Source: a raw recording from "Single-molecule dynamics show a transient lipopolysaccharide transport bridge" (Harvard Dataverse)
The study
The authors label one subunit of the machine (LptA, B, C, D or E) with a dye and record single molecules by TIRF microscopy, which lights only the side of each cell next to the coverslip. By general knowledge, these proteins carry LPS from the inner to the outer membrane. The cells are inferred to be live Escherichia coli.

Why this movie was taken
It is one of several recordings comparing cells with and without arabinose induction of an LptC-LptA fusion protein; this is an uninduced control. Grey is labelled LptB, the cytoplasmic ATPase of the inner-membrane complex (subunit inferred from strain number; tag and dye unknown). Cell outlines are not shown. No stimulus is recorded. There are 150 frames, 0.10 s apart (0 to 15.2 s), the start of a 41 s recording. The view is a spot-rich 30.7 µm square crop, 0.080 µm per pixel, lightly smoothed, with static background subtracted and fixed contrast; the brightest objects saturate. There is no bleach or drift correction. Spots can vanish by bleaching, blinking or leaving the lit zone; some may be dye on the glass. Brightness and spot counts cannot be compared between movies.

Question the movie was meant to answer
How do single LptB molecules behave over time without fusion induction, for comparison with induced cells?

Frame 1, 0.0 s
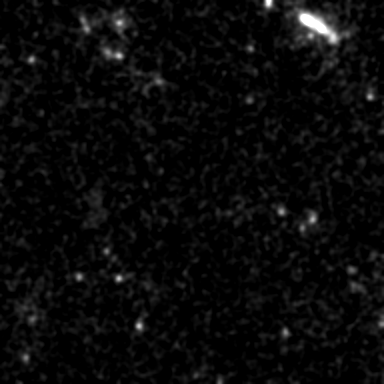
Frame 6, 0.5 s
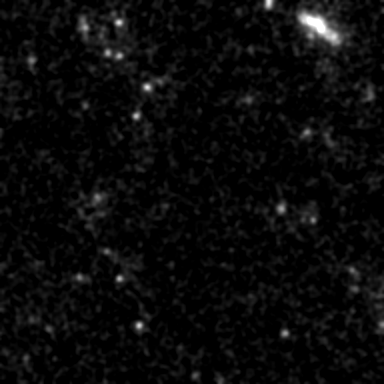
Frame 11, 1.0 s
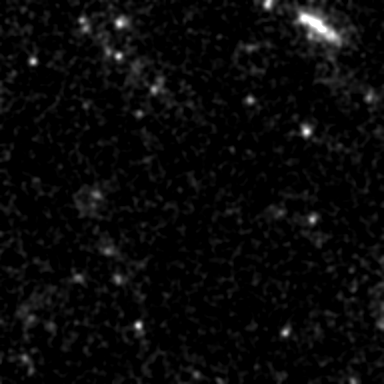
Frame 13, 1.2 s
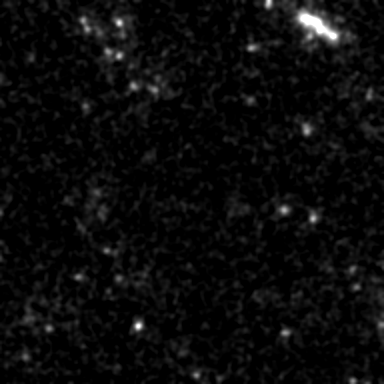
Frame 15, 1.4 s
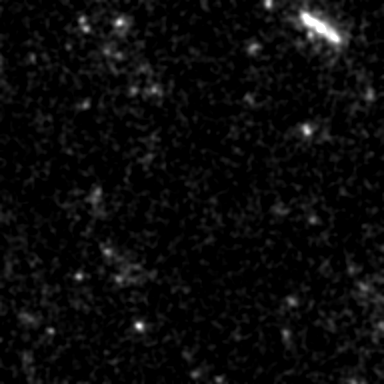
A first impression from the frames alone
Two sites about 0.9 µm apart are filled in turn, emptied for seconds, then filled again in the same order. Seen: LptB holds the first site from 0.0 to about 2.6 s. Both sites are lit at about 2.7-3.5 s. The second is compact at 3.9 and 5.2 s, and the first is lit again at 4.7 s. Compact signal is then lost or very weak at both sites until about 9.5 s, when the first site refills (9.5-9.9 s), followed by the second (10.8-10.9 s). The notes treated part of this as a pair trading brightness and did not connect the later return. Inference: two stable docking positions on one cell may be used repeatedly by mobile LptB complexes. Simultaneous signal at about 3 s requires at least two emitters at that time. Two still molecules with independent blinking are the main alternative.

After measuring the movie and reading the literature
Two wandering molecules, not two refilled docking sites
In one cell area, two spots of labelled LptB about 0.9 µm apart light up, fade and return, but apart from one that sits still for the first 3 seconds they wander by a few tenths of a micrometre or more and do not settle again at the starting point, so they look like a few slowly moving molecules rather than two fixed docking sites used in order.

Tests that could not be run come first. The source paper could not be opened, the last 26 s of the recording were not available, no cell outline exists, and clusters of several still blinkers were not simulated. Everything below concerns one cell area.

The first reader saw two places, 0.9 µm apart, filled by LptB in turn, emptied, then filled again in the same order. The light is there; fixed sites are not. One spot sits at A with a spread of 24-27 nm in frames 1-26, like a static control. A second appears at B in frame 27, and both are resolved in 9 of 9 frames to 35, so one hopping molecule cannot explain this part. From frame 31 the A-side signal lies 97-275 nm from its start, then dims, then reappears 75-402 nm away. B covers about 1 µm. A still A beside a moving B, fitted the same way, reached at most 61 nm spread against 141-150 observed, in 0 of 50 runs.

After both disappear, the return at 9.5 s passes near A and ends 398 nm away within seven frames; the later B signal lies 274-413 nm from B's earlier pause. Only 3 of 31 later A-side localisations lie within 90 nm of A's start. A visit at 6 s is not followed by B. Two cycles share an order half the time by chance.

Ordinary movement, fading and re-entry is enough. That the still and wandering A are one molecule, and that still means bound, are inferences.

Against my reading: the strips are reused; traces are weakly positively associated in one window (p 0.06), and x steps correlate (0.52), so slight cell movement is not excluded; and my still-then-moving detector fires falsely on 7-18% of injected still spots, so main's 13 of 56 barely exceeds the 10.0 expected, and other4 falls below. The neighbour-release test (16 of 125 vs 13.3) inherits that weakness. Revisits exceed a crude null in 6 of 6 movies, with or without arabinose, which I do not interpret.

Could processing make this? Smoothing, enlargement and background subtraction leave a static spot at 27-32 nm, so they do not create the wandering. Saturation affects amplitudes, so I do not use brightness to identify molecules. Projection matters: a spot moving over a curved surface or out of the lit zone looks like an emptied site. The 15 s excerpt limits any claim about repeated order.

The nearest paper I opened, on SecA (PMC7809386), reports mobile and temporarily still forms and returns to the same spots. Nothing beyond one similar LptB example is left as new.

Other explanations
1. Two stable docking sites refilled by exchanging complexes: about 4%. For: mobile visits land within 0.32 µm of an earlier one more often than a haze null in 6 of 6 movies (main 41 of 81 vs 17.9 expected; induced other6 66 of 102 vs 28.7). Against: positions miss by several times the 30 nm precision, late spots do not stop, order fails at 6 s. The null ignores cell shape and reappearance, and is exceeded with and without arabinose.

2. Two still molecules blinking independently (first reader's alternative): about 2%. Fits A before frame 31 only; later spread excluded by simulation.

3. Several still emitters within each 0.3-1 µm patch, blinking in turn: about 5%. Not simulated. For: would give reuse and apparent hops. Against: gradual drift in frames 94-100 and B's frame-to-frame path.

4. One molecule hopping: about 2%. Excluded in frames 27-35. Possible for the late A-then-B visits, but frame 105 shows both (dBIC 36).

5. Whole-cell wobble: about 4%. For: positions in y correlate (0.57) and x steps correlate (0.52). Against: y steps -0.26, vector correlation -0.03, p 0.38, only 11 steps, and A stays still as B moves in 27-30.

6. B's arrival frees A: about 3%. 16 of 125 unlocking events followed an arrival, vs 13.3 expected. This test is weak: injected still spots imply about 59 of those 125 are false.

7. Stage drift or repeated frames: excluded as main cause; static spot at 138,325 has SD 27/32 nm over 15 s, no repeated frames.

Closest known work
- PMC7809386 (SecA in live E. coli), passages opened: nearest paper opened. Same: a membrane-associated ATPase with interconvertible mobile and temporarily immobile forms; with CCCP it 'repeatedly but transiently localized to the same spots'. Differs: another protein, and the repeats were with the proton-motive force lost. Left as new: only that one LptB example looks similar; no new principle.
- PMC10842706 (Törk et al. 2023, source), not openable. By title, bridges are transient; two reused sites not checked.
- PMC5147803 (TonB and FepA), passages opened. Same: single molecules confined to small patches (TonB radius about 0.27 µm). Differs: no ordered refilling.
- PMC11898776 (LPS transport by WGA), passages opened. OM docking points are not limiting, and bridge formation is spatially controlled. Differs: bulk LPS.
- PMC12153297 (basal bodies), abstract only.

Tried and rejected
- Anticorrelation of fixed-position traces: none.
- Concerted motion: vector steps uncorrelated, though x steps alone correlate 0.52 over 11 steps.
- Neighbour-triggered release: 16 vs 13.3, and the detector has a false rate of 9-20% per still track.
- Still-then-moving count as cross-movie support: narrowed after calibration; false rate 7-18%, main 13 vs 10.0 and other4 1 vs 2.9.
- Revisit test: excess over an inadequate null, not claimed; the first version was contaminated by static spots.
- First fitting script failed part-way and was rerun.
- Haze maps cannot decide one cell or two; haze centroids were dominated by steady spots and not used.
- Not run: a simulation of several still blinkers per patch; anything beyond 15.2 s.

